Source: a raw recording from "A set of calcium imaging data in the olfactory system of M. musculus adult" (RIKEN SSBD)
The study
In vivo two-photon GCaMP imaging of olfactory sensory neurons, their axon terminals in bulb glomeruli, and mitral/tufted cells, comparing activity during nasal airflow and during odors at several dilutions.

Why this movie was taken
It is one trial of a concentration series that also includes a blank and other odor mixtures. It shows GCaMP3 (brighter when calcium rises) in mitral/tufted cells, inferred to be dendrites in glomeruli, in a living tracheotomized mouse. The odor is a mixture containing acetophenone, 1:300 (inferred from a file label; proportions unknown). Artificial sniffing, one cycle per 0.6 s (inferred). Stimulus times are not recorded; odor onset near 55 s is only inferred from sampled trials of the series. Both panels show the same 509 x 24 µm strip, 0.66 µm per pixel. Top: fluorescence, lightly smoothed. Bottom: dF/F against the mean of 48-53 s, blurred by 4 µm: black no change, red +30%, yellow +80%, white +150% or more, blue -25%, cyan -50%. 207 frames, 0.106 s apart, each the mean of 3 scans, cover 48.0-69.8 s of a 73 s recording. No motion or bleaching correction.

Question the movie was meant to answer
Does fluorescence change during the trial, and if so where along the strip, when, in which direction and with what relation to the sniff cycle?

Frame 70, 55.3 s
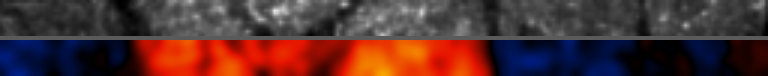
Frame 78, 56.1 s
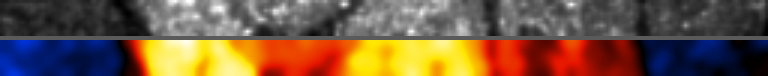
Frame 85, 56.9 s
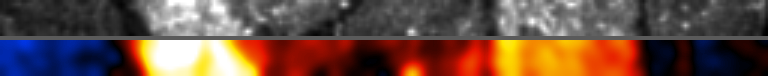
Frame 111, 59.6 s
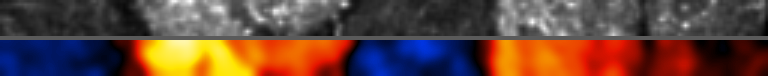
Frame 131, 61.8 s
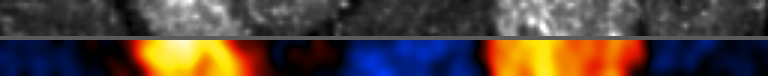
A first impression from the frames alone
One-sniff excitation turns into about ten seconds of suppression that also removes the airflow rhythm. Seen: dendrites reach about +135%, peak only once, cross baseline near 57.5 s and stay 10-15% below it until after 67 s, with almost no sniff swing. They then recover both mean and swing by 69.8 s. Neighbours remain sniff-paced throughout. Calcium clearance cannot produce an undershoot. Possible causes are lost sensory-axon release (adaptation, depolarization block, GABA-B or D2 silencing) or strong periglomerular inhibition. Suppression that outlasts the likely odor end near 61.5 s suggests a slow state change rather than ongoing inhibition by the odor. The notes report the same switch at 1:900 and 1:8100, so saturation by a very strong odor is a less likely cause.

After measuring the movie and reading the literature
One sniff's excitation, then about ten silent seconds
In one smell-processing unit of one mouse's olfactory bulb, each of four odor trials, but not a blank, gave one large burst of activity followed by roughly eight to eleven seconds with little or none of the usual response to each artificial sniff, lasting about four to seven seconds after the odor had probably gone.

No recording here shows sensory axons, glutamate or the stimulus, and no drug was applied, so the mechanism is untested. What is seen comes from one glomerulus in one mouse: 4 of 4 odor trials, 0 of 1 blank.

Before odor, the dendrites brighten with every artificial sniff. At 1:300 they give one large response, peaking at 55.7 s, then decay, pass below baseline at 57.75 s and sit near -31% (linearised, offset unknown). Sniff swing stays below a quarter of normal until 65.6 s and passes half at 66.4 s; mean and swing are back by 69 s at the original phase. The other odor trials repeat it, although at 1:900 and 1:8100 the mean had not recovered when the file ended. At 62-65 s all 22 of 22 tiles of the glomerulus have lost over half their swing in each odor trial, none in the blank.

Processing is unlikely to have produced it. Averaging three scans (0.106 s) is short beside the 0.6 s cycle and is applied equally before, during and after. Smoothing cannot remove a rhythm for seconds in one territory, the strip average hides no opposite-phase parts, and the excerpt's baseline was stable. Shifts stay within half a pixel. Axial movement alone lacks an independent channel, and the excerpt truncates two recoveries.

Part of the description is wrong: the leftmost glomerulus falls silent during odor in 4 of 4 trials, the next-but-one weakens after odor, and the fifth drops at onset. The middle one differs because silence follows its own strong excitation and outlasts the presumed odor end (about 61.7 s, inferred from neighbours) by 4-7 s.

Lost airflow input, probably sensory adaptation, is the preferred cause at about 50%. The 1:8100 trial is suggestive: rhythm partly returns late in the odor, then disappears once odor presumably ends, as if odor plus air drives the pathway but air alone does not. That is 1 of 4 trials. Three results weigh against it or leave it unsupported. Silence is not longer at higher dose. The floor matches the calcium pedestal expected from brief airflow drive, but broader drive or the slope of the baseline rhythm predicts a deeper floor, so depth only permits the idea. A slow late fall is unexplained. Private local inhibition (about 30%) remains open, and similar peaks across dilutions leave saturation possible.

The nearest paper opened, PMC8059884, reports adapting and biphasic glomerular drive, with M/T suppression accompanied by reduced glutamate. What remains new is the loss of the airflow-only rhythm for seconds beyond odor. The probable source paper could not be opened and may plot these traces. The event is real and repeatable here, a case of a known kind with mechanism unproven.

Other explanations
1. Persistent inhibition of this glomerulus by local interneurons: about 30%. For: g1 and g5 show inhibition-like drops at odor onset, and g5 excitation starts as g4 falls; a late-developing floor fits. Against: g1's silence ends about when odor does, while g4's lasts 4-7 s more; at 1:900 and 1:8100 g5 is near or below baseline by 67 s with g4 still silent. A shared source is unlikely, a private one is open. It could also explain 1:8100 as inhibition triggered by odor removal.
2. Presynaptic GABA-B/D2 control or transmitter depletion: about 10%; overlaps the leading explanation.
3. Complete depolarization block of sensory neurons by saturating odor: part of the leading class. The 1:8100 rhythm return argues against it as the whole story there. Similar peaks at three dilutions (+285, +273, +302%) mean saturation is not excluded, contrary to the first reader.
4. M/T depolarization block: disfavoured, since calcium falls.
5. Focus, motion, bleaching, offset: under 5%.
6. Residual odor acting as inhibitor or antagonist: not excluded, about 5%.
7. The cell type is inferred; if the signal were sensory axons, presynaptic loss would be direct. Not testable here.

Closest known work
NEAREST: PMC8059884 (opened), glutamate imaging on M/T dendrites. Same: adapting, suppressive and biphasic responses (3.5% of pairs), more adaptation at higher concentration, M/T suppression nearly always with lower glutamate. What is left as new: loss of the airflow-alone rhythm for 4-7 s beyond presumed odor end, not seen in the passages read.
- PMC7198493 (opened): sensory neurons lacking OMP fire 1.7 s to a mechanical puff, then are suppressed 4.7 s. Same: burst then seconds of silence; shared odor/mechanical cascade. Differs: slices, knockout; one-copy controls resisted.
- PMC4585128 (opened): 30 s of odor lowers glomerular responses for minutes by peripheral adaptation. Differs: odor probes, longer exposure.
- PMC11908152 (opened): sensitive M/T glomeruli decline at higher concentration, attributed to inhibition.
- PMC13116878 (opened): basal glomerular calcium is partly airflow-driven.
- PMC3610170 (opened): odor responses habituate over sniffs.
- PMC6397952, PMC4672005 (abstracts only): concentration-change/OFF and adaptation responses of M/T cells.

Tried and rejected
- Motion, focus, bleaching, duplicate frames, clipping: checked, not sufficient; axial motion not independently testable.
- Averaging hiding out-of-phase parts: rejected; 22 of 22 tiles lose swing at 62-65 s in all four odor trials.
- Floor depth as proof of lost airflow input: withdrawn. One model matches, two versions predict a deeper floor.
- 'Undershoot must mean active suppression below tonic level': not required, not excluded.
- 'Only this glomerulus loses rhythm': rejected.
- Silence grows with dose: not seen.
- Shared lateral inhibition timed to neighbours: poor fit at 1:900 and 1:8100.
- A check used a wrong paper id, corrected in a check.

